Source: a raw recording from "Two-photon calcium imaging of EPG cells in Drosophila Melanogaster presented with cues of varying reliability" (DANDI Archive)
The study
The authors image EPG neurons, the head-direction (compass) cells of the Drosophila central complex, in head-fixed flies walking on an air-supported ball with visual and/or wind cues. They ask how cue reliability shapes the head-direction signal, and how cues are combined and learned.

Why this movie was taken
It is one of many recordings, not chosen for what it shows. An adult female (fly 68, 60D05/GCaMP7f) saw a bright stripe rotating in open loop, independent of her turns; its speed, direction and position are not in the file. GCaMP7f brightens with calcium, a proxy for activity. The protocerebral bridge runs across the frame; each half maps the full circle of directions. Top: fluorescence, mean of 12 planes. Bottom: rise above each pixel's 20th percentile, smoothed, so steady signal is removed and leftover brain movement can show. 138 frames, about 0.22 s apart, 0-29.88 s; two volumes averaged per frame; rotated 90 degrees, motion-corrected in plane, fixed contrast, bleaching uncorrected. Scale not recorded. Ball heading (0-27 s) stayed between about +17 and -63 degrees, nearly constant from about 5 to 11 s.

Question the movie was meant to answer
How is EPG activity distributed along the bridge over time while the stripe rotates, and does it change with the fly's own turning?

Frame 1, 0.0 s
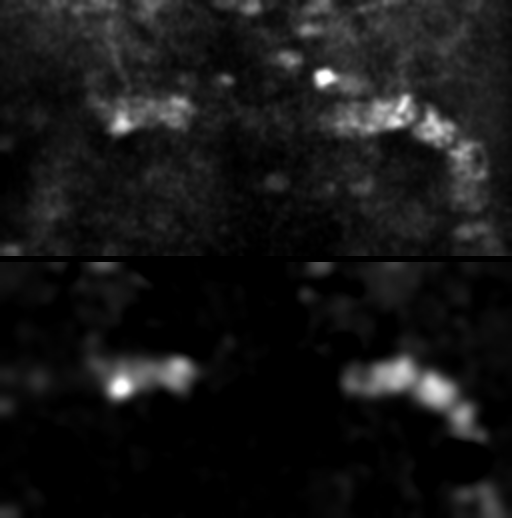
The EPG neurons hold a broad heading signal in both halves of the protocerebral bridge. Each EPG cell has dendrites in one wedge of the ellipsoid body and sends its axon to one bridge glomerulus, so the ring's single activity bump is copied once per half. From other work, recurrent excitation and broad inhibition, including from Delta7 neurons in the bridge, sustain the bump; PEN neurons shift it when the fly turns, and visual ring neurons, which inhibit EPGs, tie it to landmarks. Here the stripe rotates regardless of her turns, so visual and self-motion inputs can disagree. The test is which one the bump follows, if either.

At this moment, GCaMP7f is raised across several neighbouring glomeruli in the right-hand half, strongest mid-arm and fading toward the midline. Farther out, that arm is visible in raw fluorescence but shows little rise, so those axons are near their own baseline. The other half has two peaks, a compact lateral one and a medial one, with weaker signal between; its outer arm is faint, perhaps partly outside the imaged planes. Bright spots above the bridge, probably EPG somata or neurites, mostly vanish after baseline subtraction, so their signal is largely steady. One frame cannot show direction of movement.

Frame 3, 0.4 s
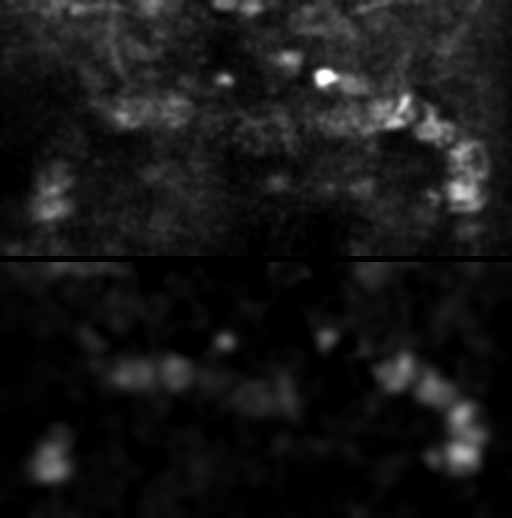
The EPG bump is shifting along the ring, and both bridge copies move together. In the right-hand half, activity reaches progressively farther down the arm: the outer glomeruli, near baseline at first, now carry the strongest rise, while the medial ones have dropped out. In the other half, the mid-arm peaks dim, a weak rise appears near the midline, and the outer end switches on, faintly at 0.2 s and clearly by 0.4 s.

From other work, the halves are arranged so that a moving bump travels the same way across the whole bridge and re-enters at the opposite end of each half. Outward movement here, with wrap-around there, fits one such shift. Remaining mid-arm signal may be slowly clearing calcium, though out-of-plane movement could add to the change.

The outer arm that I suspected was outside the planes is at least partly imaged, so it was probably quiet. Stripe motion or her own turning could be driving PEN or ring-neuron input; this interval cannot separate them.

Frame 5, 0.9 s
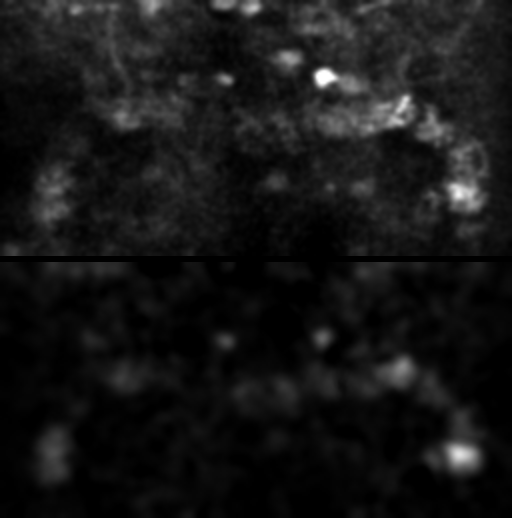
The EPG bump has concentrated at one end of the ring map, and its shift appears to have slowed. In the right-hand half, the outermost glomeruli stay strongly active while those just medial to them fall sharply by 0.7 s and remain low. Across the midline, both mid-arm peaks keep fading to 0.7 s and the medial one stays low, whereas weak activity persists near the midline and at the outer end. This pairing still fits one bump split across the map's edge in that half. Lost EPG drive plus calcium clearance could explain the trailing fade, with broad inhibition probably helping to sharpen the bump.

One mid-arm site does not fit: the right mid-arm glomerulus dims at 0.7 s, then partly recovers by 0.9 s, and the lateral mid-arm peak of the other half recovers slightly with it, as faint signal returns in the right medial glomeruli. Clearing calcium, which I suggested earlier, cannot alone explain a rebound, and its appearance in both halves suggests that it comes from the shared ring. The medial signal could be wrap-around, but a second weak input or out-of-plane movement remains possible. Nothing here separates stripe-driven from turn-driven shifting.

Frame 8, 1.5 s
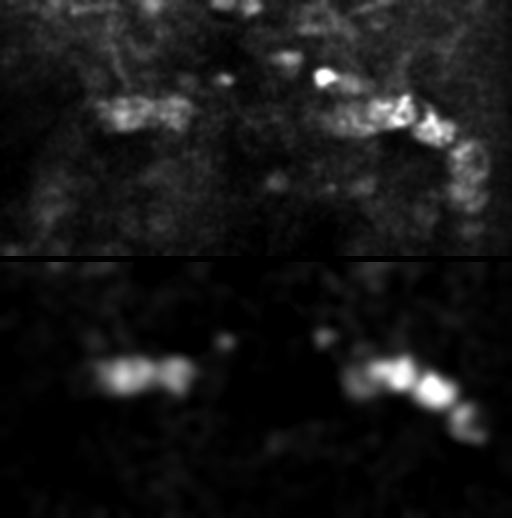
The EPG network has moved its heading signal to a different part of the ring map, through a weak and fast passage rather than a clean slide. Faint activity travels outward through the right medial glomeruli, beside the midline at 0.7-0.9 s and farther along by 1.1 s, which fits the bump wrapping around. Yet the right mid-arm glomerulus already strengthens at 1.1 s while the outermost site is still strong and those between stay dim; by 1.3 s the outer site has collapsed and mid-arm activity dominates. The other half switches in step, losing its outer and midline signals as its mid-arm returns. The rebound I noted at 0.9 s was probably the start of this. In ring attractor models a bump can slide or jump when its input moves (PMC5306390), so a sweep with a partial jump would fit. Most spots above the bridge barely change, arguing against brain movement.

By 1.5 s the bump is stronger and shifting again, outward in the right half and toward the midline in the other, the same direction around the ring as before. Visual input could have favoured the new site, but stripe position is unknown.

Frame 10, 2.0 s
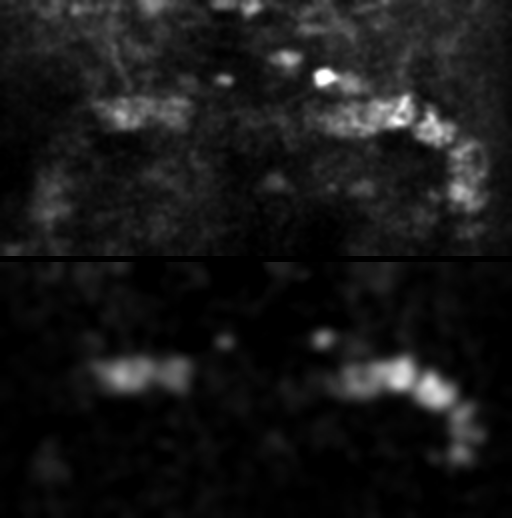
The EPG bump has stopped advancing and is losing strength and spreading instead. In the right-hand half, the same two mid-arm glomeruli still lead, but both dim by 2.0 s, the outer one more. Their medial neighbour gains at 1.7 s and stays active, though weaker, at 2.0 s. In the other half the medial patch fades more than the lateral one. The centre of activity moves by only about 10 degrees of the ring map, so the outward drift I described at 1.5 s has stalled rather than clearly reversed.

At 2.0 s, weak activity also reappears at the outer ends of both halves and beside the midline, the pattern seen before mid-arm activity took over. The bump may be starting to pass on again, or a second site may be gaining as the main one weakens; one frame cannot tell. The spots above the bridge do not dim, which argues against a general loss of signal. In related work on walking flies, EPG bump intensity, but not width, grew with turning speed (PMC5440168). Weaker or conflicting input could explain the change here, but neither is measured.

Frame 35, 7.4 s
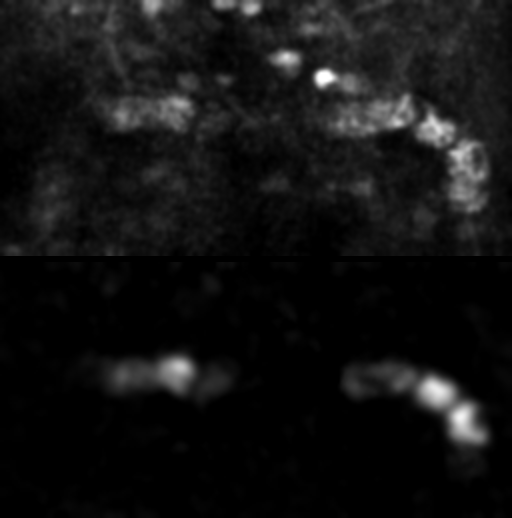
The EPG bump has kept circling the ring, completing about three more circuits, and the last of them falls while the ball heading is nearly constant, which makes her own turning an unlikely driver. Right mid-arm activity returns at about 3.2, 5.1 and 7.0 s, an interval of 1.9 s each time. The rotating stripe, acting through ring-neuron inhibition of EPGs, now seems the better explanation, although stripe position is unknown and a regular rhythm does not prove locking.

Mid-arm activity dims and spreads by 5.9 s as both outer ends switch on; they dominate from 6.1 to 6.8 s with weak midline signal. That weak signal then extends outward through the right medial glomeruli, and mid-arm activity returns at 7.0 s. By 7.4 s the bump is concentrated and shifting again, outward on the right and toward the midline in the other half. This again favours a weak, fast sweep, and the dimming at 2.0 s was the start of a transit, since both outer ends took over by 2.2-2.4 s.

Bump strength varies around the ring, perhaps because visual drive is uneven, or because the planes sample some glomeruli poorly.

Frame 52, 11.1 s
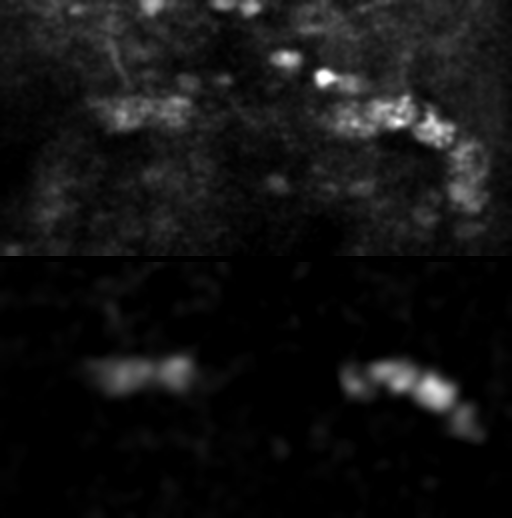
The EPG bump keeps circling the ring at a steady rate while ball heading barely changes, which strengthens the case for an external, visual driver over self-motion input through PENs. The mid-arm pattern at 11.1 s nearly repeats that at 9.2 s, so one circuit takes about 1.9 s, and the earlier transits fit that period too. A stripe turning at constant speed would explain this, but its speed and position are unknown, so locking is an inference.

The bump dims and spreads by 9.6 s, then occupies both outer ends by 9.8 s. Weak activity moves toward the midline in the other half, and the right medial glomeruli take over by 10.5 s. Mid-arm activity returns by 10.9 s in both halves. This stepwise passage supports a continuous sweep over a jump.

What has changed is strength: peak activity summed over the bridge has fallen by roughly a third since the first circuits, without any change of pace. Lower EPG gain in a fly that has stopped turning is one explanation; in other work bump intensity grows with turning speed (PMC5440168). The larger spots above the bridge stay nearly steady, but several at its upper edge brighten slightly whenever the outer ends are active, so they are probably somata or neurites of EPGs. The same sector weakens again, so visual drive is probably uneven around the ring, although poorly sampled glomeruli could contribute.

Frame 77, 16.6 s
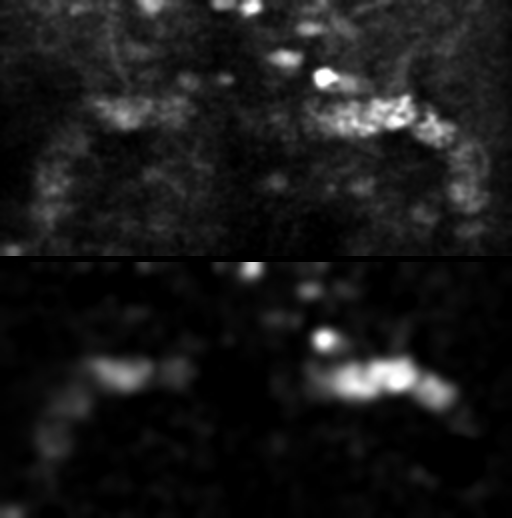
The EPG bump still circles the ring in the same direction about every 1.9 s, but it has become much stronger. Between 11.8 and 13.1 s activity rises in both halves, and peak activity over the bridge is about 50% higher by 13 s than in the circuit before. Ball heading, nearly constant until 11 s, begins to change at 12 s. EPG bump intensity grows with turning speed in other work (PMC5440168), so renewed movement or arousal may have raised EPG gain. The pace did not change, and heading spans only about 80 degrees over 0-27 s, so turning cannot supply full circuits at normal gain; this still favours the stripe.

Several spots at the upper edge also brighten from 11.8 s and one becomes newly visible. They keep rising and falling with the circuit, brightest when mid-arm activity is absent, so they probably belong to EPGs of the outer and medial glomeruli. Because some unmodulated structures brighten too, while the right outer tip hardly does, a shift in depth could add to the change.

At 13.7-14.4 s and again at 15.5-15.9 s the right outer tip fades while the other half's outer end is still rising. The copies in the two halves are offset by half a glomerular step (22.5 degrees; PMC9477501), so those ends need not peak together. Activity then moves outward through the right medial glomeruli, and mid-arm activity returns by 16.6 s.

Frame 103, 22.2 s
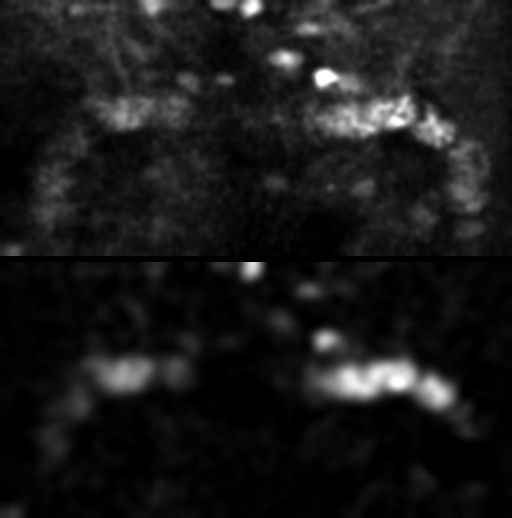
The EPG network still carries one bump around the ring at an unchanged pace and direction. Its pattern at 22.2 s closely matches 16.6 s, three circuits earlier at about 1.9 s each. Sustained drive from the stripe still explains this best. The network shows no obvious weakening of its response, although bleaching is uncorrected.

Within the latest circuit, the bump moves outward on the right and toward the midline in the other half until 20.9 s. By 21.4 s it has crossed the map's edge, then lingers until 21.8 s in the right medial glomeruli and the other half's outer end, which is about as bright as that half's lateral mid-arm had been, before mid-arm activity returns. The right outer tip peaks first, at 21.2 s, and is already fading as the other outer end reaches its maximum at 21.6 s. That order again fits one bump read out with a small offset between the halves.

One spot beside the right arm dims at 21.4-21.8 s and recovers by 22.0 s with mid-arm activity, so it is probably a soma or neurite of EPGs projecting there. Spots at the upper edge do the opposite, brightening at 21.4-21.8 s, as expected for EPGs of the outer and medial glomeruli.

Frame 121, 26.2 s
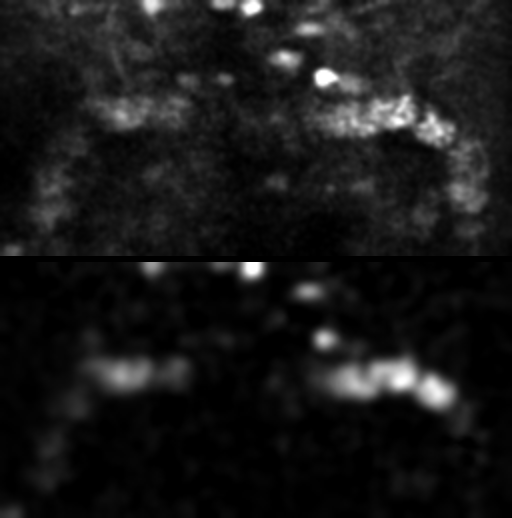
The EPG network is still carrying one bump around the ring in the same direction, with no lasting change in pace or width. The arrangement at 26.2 s closely matches that at 24.2 s, about 2.0 s earlier, although right-arm activity is somewhat weaker. One weaker pass does not establish fatigue. Steady drive from the stripe still fits best, but its position is unknown, so locking remains an inference.

In this circuit, mid-arm activity peaks near 24.4-24.6 s. By 25.3 s both outer ends are strongly active, with weaker signal near the midline that extends outward through the right medial glomeruli until 25.7 s. Outer and medial glomeruli of one half sharing activity is expected when a single bump straddles the map's edge. The right outer tip is as bright as its counterpart this time, so how strongly the bump occupies that tip differs from circuit to circuit.

The spot beside the right arm again dims and recovers with mid-arm activity, supporting my guess that it belongs to EPGs projecting there.

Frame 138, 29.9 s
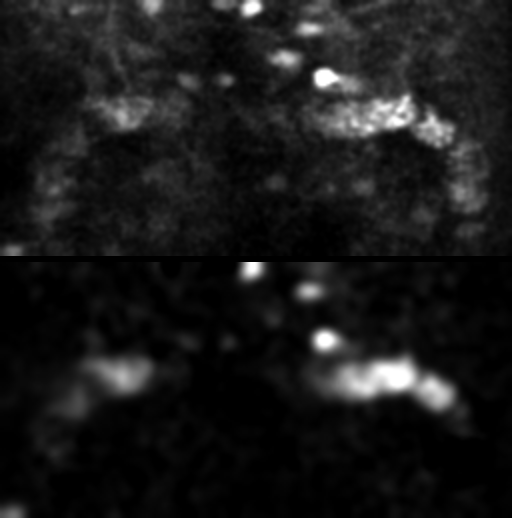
The EPG bump returns to nearly the same arrangement after about two more 1.9 s periods, but neither of the last two circuits looks like a complete sweep. After the mid-arm peak at 26.4 s the right outer tip responds only weakly, near 26.8 s, and is almost silent by 27.3 s. The other half's outer end and the right medial glomeruli are strongly active by then, and activity spreads outward from them to the mid-arm by 28.1 s.

The next passage repeats this. From 27.9 to 28.4 s the bump strengthens mid-arm in both halves and edges forward. At 28.6 s it weakens and the other half's medial patch disappears. By 28.8 s that half's outer end is bright and the right signal extends to medial glomeruli; by 29.2 s mid-arm activity is gone. The right outer arm stays weak, and the other half shows only faint midline signal.

The bump apparently skips much of one sector. It could have jumped, with broad inhibition suppressing the old site, or retreated through the medial glomeruli, before advancing again by 29.9 s. The rhythm stays on schedule, which fits a steadily turning stripe better than a lapse in visual drive, but stripe position is unknown.

Continuous one-way circling is therefore not certain for these two circuits. The spot beside the right arm also stays bright as mid-arm activity collapses at 28.8-29.0 s, weakening its proposed link to those glomeruli.

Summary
EPG neurons carry one heading estimate around the ellipsoid body ring, copied into both halves of the bridge. From other work, recurrent excitation and broad inhibition sustain this bump, PEN neurons shift it when the fly turns, and ring neurons tie it to landmarks. Here the bump circled about 15 times, outward in the right half and toward the midline in the other, re-entering at the opposite end of each half (0.2-1.3 s, 5.9-7.4 s, 24.4-26.2 s). Right mid-arm onsets were 1.90 s apart on average, varying by only about 0.05 s, roughly 190 degrees per second, even while ball heading was nearly constant (5-11 s). Activity usually crossed the map's edge quickly or weakly. Bump strength fell by about a third to 9-11 s, then rose abruptly at 11.8-13 s as ball heading began to change again. The passages at 26.6-27.3 and 28.6-29.2 s seemed to skip part of the ring, yet mid-arm activity returned on schedule. The rotating stripe, probably through ring-neuron inhibition, explains this best.

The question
The movie answers this largely. EPG activity forms one bump per half, sometimes split between a half's two ends, and it sweeps both halves together every 1.9 s. Frames at 1.5, 7.4 and 22.2 s show different phases; 22.2 and 29.9 s nearly match, four periods apart. The pace is the same whether or not ball heading is changing, and heading spans only about 80 degrees, so turning does not plausibly drive the circuits. Other recordings of this study agree: in fly 63 the bump circled about every 1.9-2.0 s while the ball stood still for over 20 s, and in another recording of this fly one circuit took about 17 s, with the ball nearly still for most of it. A pace shared between flies but different within one fly points to the stimulus. Turning or walking may instead affect bump strength. Stripe position is missing, so locking, lag and offset to the stripe remain untested.

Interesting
1. The EPG bump weakens or speeds up in the same sector, the right outer and left medial glomeruli, on most laps. In this fly's slow recording, one crossing of that sector was also weak, so calcium lag alone is unlikely. The stripe might be out of view there, as in arenas with a gap behind the fly (270-degree display in PMC10881393), or inputs might be uneven; plane sampling could contribute. The sector is moderately certain, the cause is not. Changing the stripe's start position and imaging the ellipsoid body would separate these.

2. The bump was weakest around 9-11 s, late in the steady-heading period, and about 50% stronger from 13 s, as heading began to change. In two recordings of fly 63 the bump was likewise weak while the ball stood still and strong once it moved, and EPG bump intensity grows with turning speed in other work (PMC5440168). Movement or arousal probably raises EPG gain. Confidence is moderate: heading changed as much in the first 4 s, when peaks were lower, some unmodulated structures also brighten, so depth may contribute, and the brightest later peaks reach the display ceiling. A calcium-independent red marker and full ball velocities would test it.

3. EPG activity nearly skips the outer right glomeruli on the last two passages (26.6-27.3 and 28.6-29.2 s) but keeps its schedule. The bump may jump, or briefly retreat, and be recaptured by the stripe. Confidence is low at this frame rate. Faster imaging, brief stripe blanking and Delta7 silencing would test it.

